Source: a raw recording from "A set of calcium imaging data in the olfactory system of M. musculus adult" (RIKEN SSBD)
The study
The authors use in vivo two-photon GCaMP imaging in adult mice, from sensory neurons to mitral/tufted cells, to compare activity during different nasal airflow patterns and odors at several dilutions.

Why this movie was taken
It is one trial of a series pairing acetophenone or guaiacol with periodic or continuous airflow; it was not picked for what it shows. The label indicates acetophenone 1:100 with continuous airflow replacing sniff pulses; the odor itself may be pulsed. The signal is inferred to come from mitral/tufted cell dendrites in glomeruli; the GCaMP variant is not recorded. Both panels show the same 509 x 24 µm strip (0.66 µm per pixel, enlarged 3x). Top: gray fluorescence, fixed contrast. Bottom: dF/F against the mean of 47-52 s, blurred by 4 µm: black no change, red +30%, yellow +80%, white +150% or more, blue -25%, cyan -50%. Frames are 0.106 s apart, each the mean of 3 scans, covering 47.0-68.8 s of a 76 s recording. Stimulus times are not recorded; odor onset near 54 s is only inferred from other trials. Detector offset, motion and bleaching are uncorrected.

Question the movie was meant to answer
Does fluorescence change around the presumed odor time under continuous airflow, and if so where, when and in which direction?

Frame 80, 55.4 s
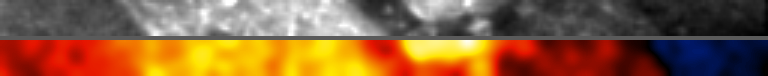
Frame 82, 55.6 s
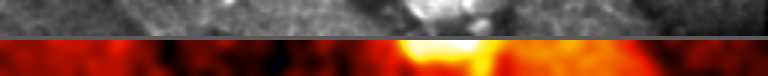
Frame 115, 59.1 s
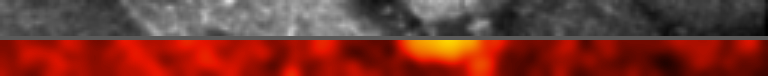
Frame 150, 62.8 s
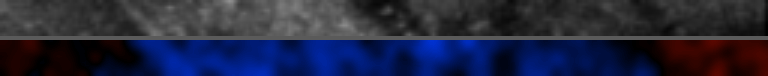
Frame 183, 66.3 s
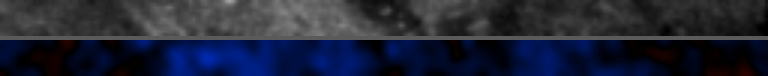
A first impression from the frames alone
The most strongly sustained glomerular stretch plunges about 30% below rest when its next beat is due. Seen: at 60.0 s the stretch is about 60% up. At 60.7 s it is deeply below baseline with sharp edges, while the small tuft, wider region and far end are still slightly raised, and by 61.9 s its deficit is much shallower. Troughs within the train stayed above baseline, so this depth appears only when the train stops. Inference: inhibition or after-hyperpolarization may build up during the train and be masked by residual calcium and input, or sensory axons may lose their tonic release below the resting rate. A sharply bordered plunge limited to one compartment argues against bleaching, global movement or a vascular effect as the main cause. An omission-like response is conceivable, but simple offset suppression is the more economical reading.

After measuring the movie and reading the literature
A scent-driven glomerulus goes quiet after odor ends
In six of six recordings of one patch of mouse olfactory bulb, a brightly responding region fell about 30% below rest when a pulsing odor stopped, and in both recordings with periodic airflow it failed to answer the next air puff while neighbors kept responding, which argues against a reaction to a missing beat; the cause is untested.

First, what could not be tested. There is no odor or airflow trace, blank-air trial, reference dye, sensory-axon recording or varied train length, so neither the cause nor any build-up over the train is established. One test went against my reading: loss of air beats does not follow odor drive across regions (10 region-trials, Spearman -0.20).

The plunge itself is real. In the large stretch, probably one glomerulus or a tight group, fluorescence drops about 30% below rest 0.74 s after its last odor beat, against a baseline scatter of 2.4%. It recurs in 6 of 6 movies of this field, with both odors and both airflow regimes, at -30 to -37%. In the two periodic-airflow trials it exceeds the lowest ordinary trough by only about 0.11. Its borders match the stretch, and movement and clipping do not explain it. Averaging three scans could not create so long and local a dip. The gray panel gives a deeper value, so true depth is uncertain.

Two details change. The small tuft was not spared in acetophenone trials: it beats later and dips later. And troughs in the train were not all above baseline; they sink to -0.06. In acetophenone trials the last fall follows earlier falls until the point where the next odor beat would have cut it short.

The periodic trials test the omission idea. In both, D and E keep beating, so air puffs very probably continue, yet the large stretch gives only about a tenth of its normal first beat, in all ten sub-blocks measured. In one trial the next beat is nearly normal; in the other recovery takes longer. A phase-free fit confirms the loss strongly in trial 152 but only weakly in 147, where its window includes the returning beat. In 147 the returning beat rises from the deepest trough, so an indicator floor is not the reason. With continuous airflow no clear echo at the beat rate follows in 4 of 4 trials.

I conclude offset suppression, about 85% over omission, for this stretch only. Adapted sensory input or bulb inhibition could each cause it; preference for the former is slight. The nearest paper opened, PMC8059884, ties sub-baseline mitral/tufted signals to reduced glutamate input. What may be left as new is the missed air beat, in two trials of one field. The likely source paper could not be opened and may plot these same trials. A direct test would vary pulse number while recording glutamate input and air-evoked beats afterward.

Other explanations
1. Omission response: about 5%. Against: lost beat with neighbors still beating (2 of 2), no clear beat-rate echo after odor in B in 4 of 4 continuous trials (0.004-0.047 against 0.017-0.051 before), minimum at 0.74-1.06 s rather than at the 0.60 s period. For: only one interval used, so fixed delay and expected beat cannot be fully separated.
2. Mitral/tufted inhibition or after-hyperpolarization built up over the train: about 40%, may coexist. For: troughs sink by 0.008-0.029 per beat in 6 of 6, slow recovery, poor link between drive and loss. Against: drift also fits adaptation. Accumulation needs varied pulse numbers: not testable.
3. Adapted sensory input or lost tonic release: about 50%. For: B stops answering air. Against: D in 147. Needs axon or glutamate imaging: not testable.
4. Airflow or valve change at odor end: under 5% in periodic trials (D and E continue); about 10% as contributor in continuous trials, where it cannot be checked.
5. Motion, focus, bleaching, blood: under 5%; sharp borders, no shift, fast drop and partial recovery. Slow blood changes may add to the small late deficit.

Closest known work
Nearest opened: PMC8059884 (passages): mitral/tufted suppression below baseline often accompanies lower glutamate, which the authors say could reflect OSN adaptation, receptor inhibition or lost tufted-cell drive. Same: sub-baseline signals. Different: passages read concern odor-evoked suppression, not a dip after strong excitation. Left as new, if not in the unopened source: B's missed air beat after odor, in 2 trials.
PMC6597857 (passages): suppression after single inhalations is rare (9% and 2%) and also occurs with clean air; no after-odor test in what was read.
PMC8578712 (passages): glutamate adaptation across inhalations is reduced by blocking postsynaptic receptors, so circuit feedback contributes.
PMC3578271 (passages): juxtaglomerular OFF cells, a possible inhibition source; no glomerular undershoot in what was read.
PMC7378796: airflow locking, no after-odor test in what was read.
PMC3610170, PMC4672005, PMC6397952, PMC8127944: passages on habituation, adaptation or concentration change; no matching undershoot seen.
PMC4585128, PMC4219419: keyword search, no match.
Not opened: Patterson et al. 2013, cited in PMC8059884.

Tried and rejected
Rejected: that lost air beats follow odor drive (Spearman -0.20, p = 0.58, 10 region-trials). C loses beats after acetophenone (0.05, 0.19, 0.57 of baseline) and partly after guaiacol (0.60, 0.63, then 1.12); D in 147 was driven yet enhanced (2.02, 1.26). L fell to about 0.3 in 152 under both measures; in 147 its fixed-phase values are negative while the phase-free fit gives 1.44-0.69, so its phase moved and it is no clean loss.
Rejected: single-compartment dip (C undershoots later); any clear beat-rate echo (the measure does find 0.31-0.33 in periodic baselines).
Not usable: early-fall comparison for guaiacol, because in-train falls turn up too soon. Not proven: complete silencing, since the post-odor gray floor differs between trials (0.121-0.163). C is saturated in up to 37-43% of pixels in 146 and 145, so its peaks are not used.
Averaging: three-scan averaging and 4 µm blur hide events shorter than about 0.1 s but cannot make a sub-rest dip lasting over 0.5 s or remove a 0.6 s beat from one region only. The excerpt ends at 68.8 of 76 s, so full recovery is unseen.

